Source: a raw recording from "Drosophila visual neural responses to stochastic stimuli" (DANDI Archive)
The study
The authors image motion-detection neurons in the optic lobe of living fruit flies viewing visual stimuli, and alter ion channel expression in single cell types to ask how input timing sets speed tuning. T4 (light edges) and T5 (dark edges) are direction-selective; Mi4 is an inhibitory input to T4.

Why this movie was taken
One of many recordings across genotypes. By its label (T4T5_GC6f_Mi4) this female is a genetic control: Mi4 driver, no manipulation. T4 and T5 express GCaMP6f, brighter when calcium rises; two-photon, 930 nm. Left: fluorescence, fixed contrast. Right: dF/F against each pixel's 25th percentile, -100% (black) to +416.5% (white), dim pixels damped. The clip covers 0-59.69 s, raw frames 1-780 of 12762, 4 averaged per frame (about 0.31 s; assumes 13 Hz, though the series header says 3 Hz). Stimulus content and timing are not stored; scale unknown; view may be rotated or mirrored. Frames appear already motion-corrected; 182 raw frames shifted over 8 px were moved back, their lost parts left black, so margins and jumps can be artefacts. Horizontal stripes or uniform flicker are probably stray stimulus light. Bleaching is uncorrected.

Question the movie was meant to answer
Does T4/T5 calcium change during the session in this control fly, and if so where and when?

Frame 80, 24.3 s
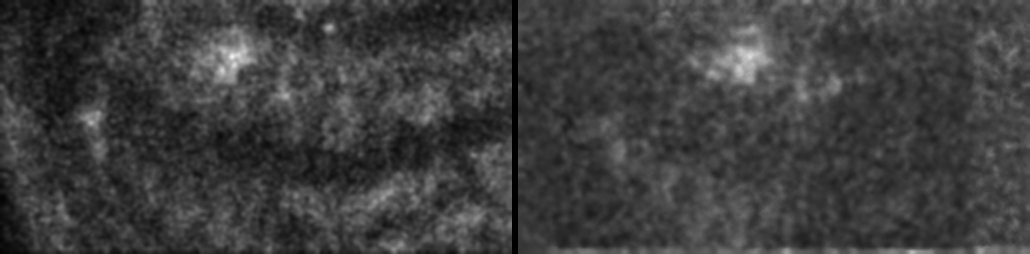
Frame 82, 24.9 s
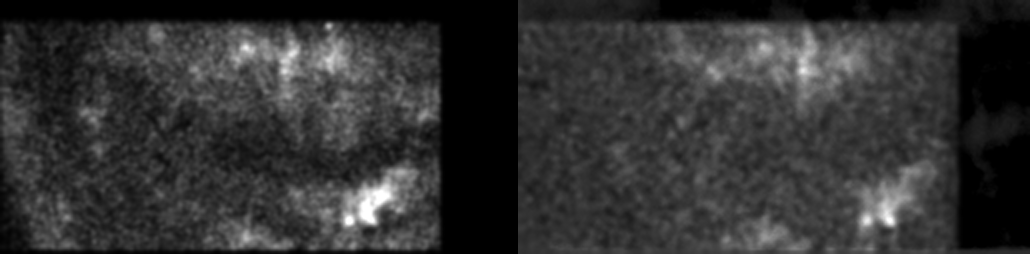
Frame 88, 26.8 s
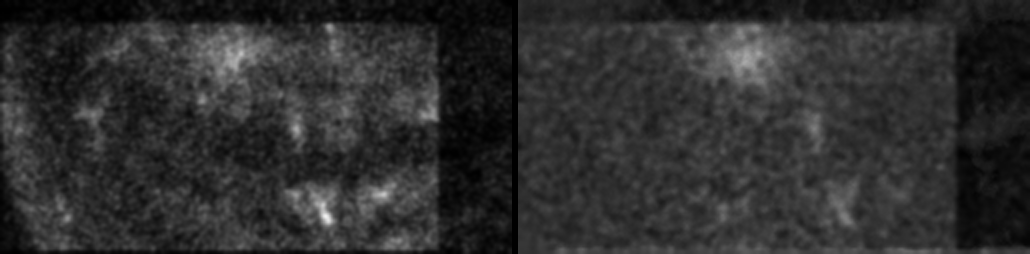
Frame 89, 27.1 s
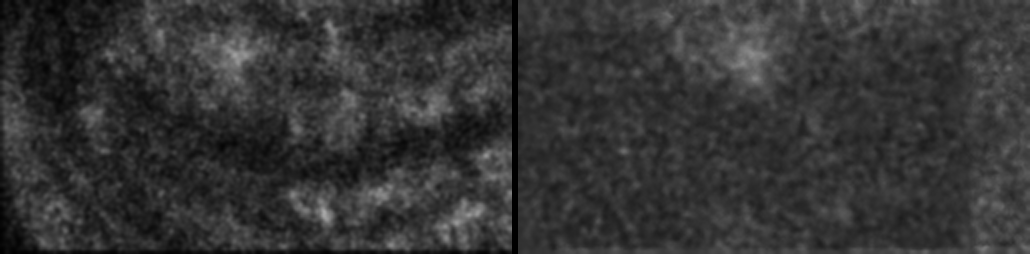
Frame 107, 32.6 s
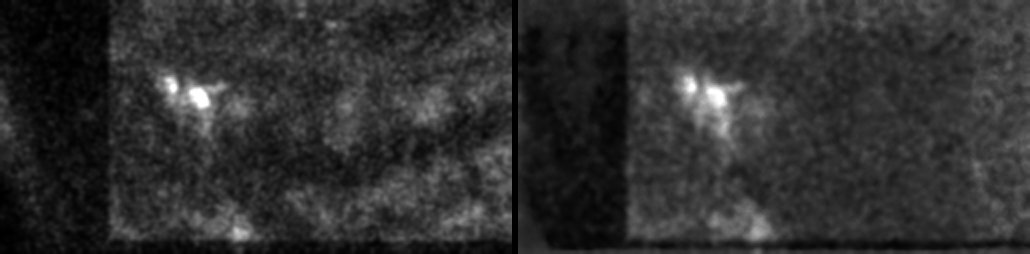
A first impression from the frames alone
Site order nearly reverses between dimming bouts, and the leading clump is strong when early but much weaker when late. In the first dimming bout the clump and its trailing process fire first (23.1-23.7 s), near the top of the dF/F range, and activity then moves into the upper band and away from the clump. In the second, activity starts weakly in the upper band (46.8 s), crosses the gap toward the clump and reaches it only at about 48.9 s, where the clump is only modestly bright at 49.2 s. The glow falls in both bouts. An inferred explanation is a dark edge moving in roughly opposite directions: reversed order plus a strong-versus-weak response at one site is what a direction-selective terminal should show. The recurrence of the spots-to-upper-band order in brightening bouts means direction need not alternate for both polarities. Adaptation, focus or simple trial variability remain possible.

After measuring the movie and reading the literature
Motion cells answer two dimmings in different orders
When the screen darkened twice, one small group of fly motion-detecting nerve endings fired early and strongly the first time but late and about four times more weakly the second, probably because a dark edge moved a different way, which these cells are already known to distinguish.

No stimulus log is stored, and in this fly the whole-field tests for a direction flip came out negative. What follows is limited by that.

T4 and T5 are the fly's first direction-selective neurons: T4 answers light edges, T5 dark edges. The first reader saw a clump of terminals fire first and strongly in one dimming bout, late and weakly in the next, and inferred opposite dark edges.

The clump contrast is seen, once per bout, in one fly. It rises from 376 to at least 962 raw units at 23.4 s, but from 387 to 534 at 48.9 s; with glow removed, about fourfold, a lower bound because of clipping. Its order against the upper band changes: clump 23.1 s then upper-left band 24.3 s, versus mid-upper band 46.8 s then clump 48.6 s. 'Nearly reverses' is too broad: part of the upper band is active with the clump in bout 1 and again in bout 2, and the whole-field cosine is +0.06.

Could processing make this? Four-frame averaging gives 0.31 s bins, too fine to invert lags of 1.2-1.8 s. Display clipping shrinks, not creates, the contrast. I used the fluorescence panel, not the dF/F panel. Registration could affect the 46.8 s onset, which lies in margin-shifted frames 153-154, though the band is still raised in frame 155. Residual movement affects frames 160-161. Excerpting matters most: 780 of 12762 raw frames contain only two dimming bouts, so direction is confounded with time.

Other flies shared the luminance schedule (6 of 6). Dimming order is opposite in 4 of 6 movies, strongly in 2 of 6 (visible). Brightening order is opposite in 4 of 6. The full expected pattern, with each brightening bout matching its following dimming bout, holds in 2 of 6. Site preferences agree across polarities beyond chance in 3 of 6, not in this fly as a whole, although its clump has matching indices of 0.77 and 0.80. Against: 3414 and this fly pair irregularly, and glow shape tends to pair the bouts the other way (4 of 6 for D1), a conflict I could not resolve.

Ordinary direction selectivity to roughly opposite edges remains the best explanation, at about 72%; non-opposite directions or viewing region come next. The moving edge and mechanism are untested. Strong T4/T5 selectivity to ON and OFF edges is published (PMC5582866), as are topographic, direction-specific terminal maps (PMC5047565). The source paper could not be opened. Nothing is left as new: this is an expected example.

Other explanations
1. The two edges differ in direction but are not opposite for this fly, or different parts of the screen are in view (about 14%). For: cosine +0.06 here and different site sets. Against: opposite dimming gradients in 4 of 6 movies under the same schedule. Not separable without the log.
2. Adaptation or bleaching of the clump (about 5%). For: the later bout is weaker; with one bout each, order in time and direction are confounded. Against: equal baselines (376, 387); other sites grow in bout 2 (lower-left 0.23 to 0.97, spots 0.27 to 0.91); adaptation would not flip order elsewhere.
3. Movement, focus or registration (about 5%). For: residual shift up to 5 display pixels with correlation 0.50-0.52 at frames 160-161, and the first upper-band onset of bout 2 (46.8 s) falls in margin-shifted frames 153-154. Against: clump stays in place, baseline is equal, upper band is still raised in unshifted frame 155 (365 versus 297). Focus is not excluded.
4. Trial-to-trial variability or state (about 4%). For: n = 1 bout each. Against: dimming order flips in several flies at the same bouts.
5. Stray light (under 1%): the signal is local while glow falls.

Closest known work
Nearest opened: PMC5582866 (Haag et al. 2017 eLife; passages): all T4/T5 subtypes strongly direction selective, about 0.8 per layer with gratings and with ON and OFF edges. Same: strong versus weak response to opposite edges. Differs: logged stimuli and layer averages, not visit order in single bouts. Left as new: nothing beyond one unlogged example.
PMC7069908 (Borst et al. 2019 review; passages): T4 ON, T5 OFF, four subtypes in four layers. Differs: review.
PMC5047565 (2016, diagonal motion; passages): T4/T5 terminals form topographic maps with direction-specific active regions. Differs: GCaMP5, diagonal motion.
PMC9474608 (source; tried, not readable).

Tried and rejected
Blockwise peak-time rank correlation: no movie left its null in the dimming bouts; in the brightening bouts 3 of 6 did so negatively (2291, CT1, Tm3), TNT reached the edge. Glow-shape matching, two versions: inconsistent, and tending against the calcium pairing. Median glow across movies failed on NaN from 3414; repeated successfully in a check. First-version site-preference P values ignored spatial correlation; with a spatial-shift null only 3 of 6 stand and the main movie does not. A negative result there is meaningful because the same test succeeds in TNT, CT1 and Tm3. The rule 'strong when early' does not generalise: in brightening 1 the process fires about 3 s after the first sites yet reaches dF/F 3.3. The reader's remark on repeated brightening order is partly right: B1, B2 and B3 start at the same spots here and whole-field B1-B2 cosine is +0.97, but 4 of 6 movies show opposite brightening order, so it does not show that direction was the same.

